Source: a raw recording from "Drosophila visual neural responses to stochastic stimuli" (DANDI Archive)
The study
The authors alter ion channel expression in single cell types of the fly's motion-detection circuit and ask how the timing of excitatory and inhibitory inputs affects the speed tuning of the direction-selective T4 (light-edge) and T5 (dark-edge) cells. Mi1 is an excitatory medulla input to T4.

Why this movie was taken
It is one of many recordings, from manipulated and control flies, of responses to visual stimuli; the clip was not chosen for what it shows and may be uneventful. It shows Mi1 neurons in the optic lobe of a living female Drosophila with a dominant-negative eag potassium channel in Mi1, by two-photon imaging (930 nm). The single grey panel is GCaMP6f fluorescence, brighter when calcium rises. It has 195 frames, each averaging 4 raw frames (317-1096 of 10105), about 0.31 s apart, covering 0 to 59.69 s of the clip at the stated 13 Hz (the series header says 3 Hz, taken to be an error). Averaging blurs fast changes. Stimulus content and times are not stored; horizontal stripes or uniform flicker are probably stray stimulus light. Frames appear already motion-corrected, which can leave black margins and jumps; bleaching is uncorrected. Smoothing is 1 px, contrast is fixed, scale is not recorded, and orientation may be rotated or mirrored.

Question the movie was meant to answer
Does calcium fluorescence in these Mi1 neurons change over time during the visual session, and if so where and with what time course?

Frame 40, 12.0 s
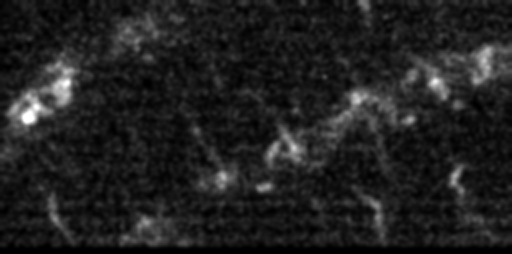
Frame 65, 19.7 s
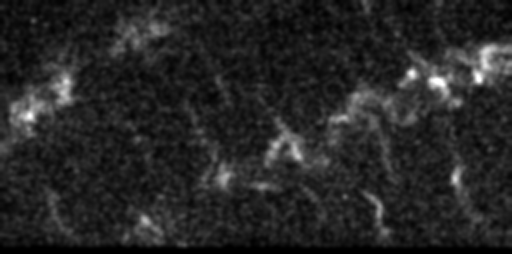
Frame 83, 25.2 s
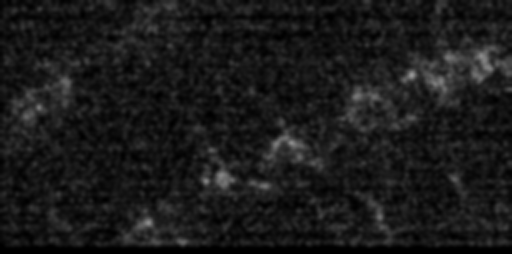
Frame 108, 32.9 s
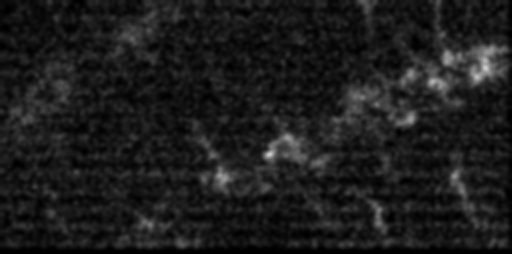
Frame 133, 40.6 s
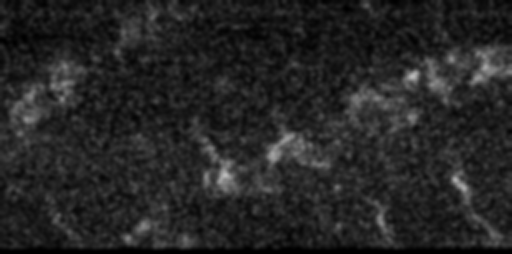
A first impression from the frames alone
Opposite calcium changes in two column groups when fluctuating light gives way to striped light. Seen: at 22.2-22.5 s the edge cluster falls almost to its floor and the central arbor loses signal while the far end rises to saturation against a slightly darker background. At 32.3-32.9 s the edge cluster falls again while the far end gains, and at 52.6 s the far end is bright with the edge cluster dim. A shared gain change or bleaching cannot give opposite signs. Inference: the two groups view different parts of the stimulus, or the far columns respond positively to a transition that removes drive from the edge columns, for example through surround or wide-field inhibition.

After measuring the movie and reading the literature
Fly neurons split at one change in light
When flickering light gave way to steady light, one group of fly visual neurons brightened while others dimmed at two of four switches, most likely because the groups view different parts of the scene, which could not be tested.

The claim that survives is narrow. At 2 of 4 switches from flickering to steadier light in this movie, the edge columns were lower and the far columns higher afterwards; at only 1 of 4, at 22 s, did they change together in opposite directions. The tests that would give the cause (receptive fields, stimulus file, retinal tracking, structural marker, matched controls) could not be run.

Mi1 neurons carry local brightness increases to T4 motion detectors. Stray light shows that the stimulus alternated every 5 s between blocks of varying brightness and blocks of nearly constant mean with fine stripes. I infer that the stripes are projector refresh at a grey level, not the pattern shown to the fly. The same alternation is in 3 of 3 other eagDN recordings.

At 22 s the edge and central arbors fall while the far end nearly doubles, above its response to any flash. The arbor pattern is preserved, shift is under 0.4 px, and neurites above the far end and under the edge cluster change in opposite directions, so motion, gain and focus are unlikely there. At 32 s far first falls and rises late; at 42 s everything falls; at 52 s the edge had already decayed. Locking to the switch is borderline: 1 of 28 shifted schedules gave as large a mean difference, but 14% gave as many opposite pairs.

The simplest account is shared drive during flicker that stops at the switch, plus an occasional local input to the far columns. Distant columns are less correlated in 4 of 4 striped blocks than in any of 4 flicker blocks. Several measurements limit this. The edge-far loss, 0.14 against 0.79, is mostly at the transition; without the first 1.5 s it is 0.53 against 0.88, and two striped blocks already give 0.66 and 0.55. Lower correlation is significant in 2 of 4 eagDN recordings, and not in this fly's second one. Mixed signs at the switch appear in 1 of 3 others; in the rest most tiles fall.

The first reader's receptive-field idea fits but is untested; the surround idea is weakened by 2 of 4 failures. Nothing can be said about eag, since the controls show other stimuli. Averaging of four frames hides order below 0.31 s, and the excerpt holds four switches.

The source paper was not readable. Nearest opened is PMC10256145, which describes local Mi1 responses with wide-field suppression. What remains new is one example of modest interest.

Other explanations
1. Far columns respond positively to removal of drive, by surround or wide-field inhibition (about 0.13). For: far rises promptly at 22 and 52 s; phase-shift test 1 of 28; in 15982658 onset maps correlate (r 0.27-0.85). Against: absent at 2 of 4 switches, count test 14%, and most tiles fall in the same fly's other recording. Untested without receptive fields.

2. Spontaneous local Mi1 events, perhaps favoured by reduced eag (about 0.10). For: the far peak exceeds all flash responses and delays vary. Against: no control with the same stimulus; stimulus unknown.

3. Focus or motion (about 0.08). For: far pattern match 0.82 at 32 s, slow change of shape across the movie, no structural channel. Against at 22 s: shift under 0.4 px, r = 0.97, opposite neurite changes.

4. Gain, stray light or bleaching (about 0.02). Against: opposite signs after row-wise subtraction, later recovery.

5. Chance overlap of unrelated local events with switches (about 0.02 as the whole account, but not excluded statistically with 4 switches).

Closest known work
Nearest opened: PMC10256145 (passages). Same: GCaMP6f in Mi1 terminals, local receptive fields, wide-field dynamic surround suppressing the local response. Different: in the passages read, no opposite-signed column groups when flicker stops, and no eag manipulation. Left as new: only the example of opposite signs at a switch, 2 of 4 here, with cause untested.
PMC10103069 (passages): small retinal saccades in a still scene activate visual neurons. Same: a possible local input. Different: not Mi1; the retina was not tracked here.
PMC8371135 (passages): receptive fields of Tm9 and Tm4 by bars and noise. Different cells.
PMC6079023 (abstract only): Mi1 calcium falls on L1 activation. No column comparison.

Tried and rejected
Rejected: a rule that far columns rise at every switch (2 of 4); independence of the groups throughout steady light (correlation recovers to 0.53-0.59 after 1.5-2 s); a far-to-mid travelling signal (forward lag larger in all 4 striped blocks at lag +1 than -1 except 42 s, where it is 0.17 against 0.22; peak at lag 0 in 3 of 4). Gain, stray light and, at 22 s, lateral motion were rejected. The tile method detects a visible sweep of activity across columns in control 15982821, so it can find column-specific timing. Redone: traces lost in two regions in a check were recovered; the stripe detector made extra splits in a check, so fixed 5 s blocks were used in a check.

Could processing have made it? Averaging four raw frames blurs order within 0.31 s, so 'simultaneous' means within about one frame. The excerpt is 780 of 10105 raw frames and offers only four switches. One image plane cannot exclude a focal change. Fixed contrast clips up to 3.5% of far pixels, which would understate the rise. Averaging cannot by itself make opposite signs; prior motion correction could in principle, but measured shift at 22 s is small.

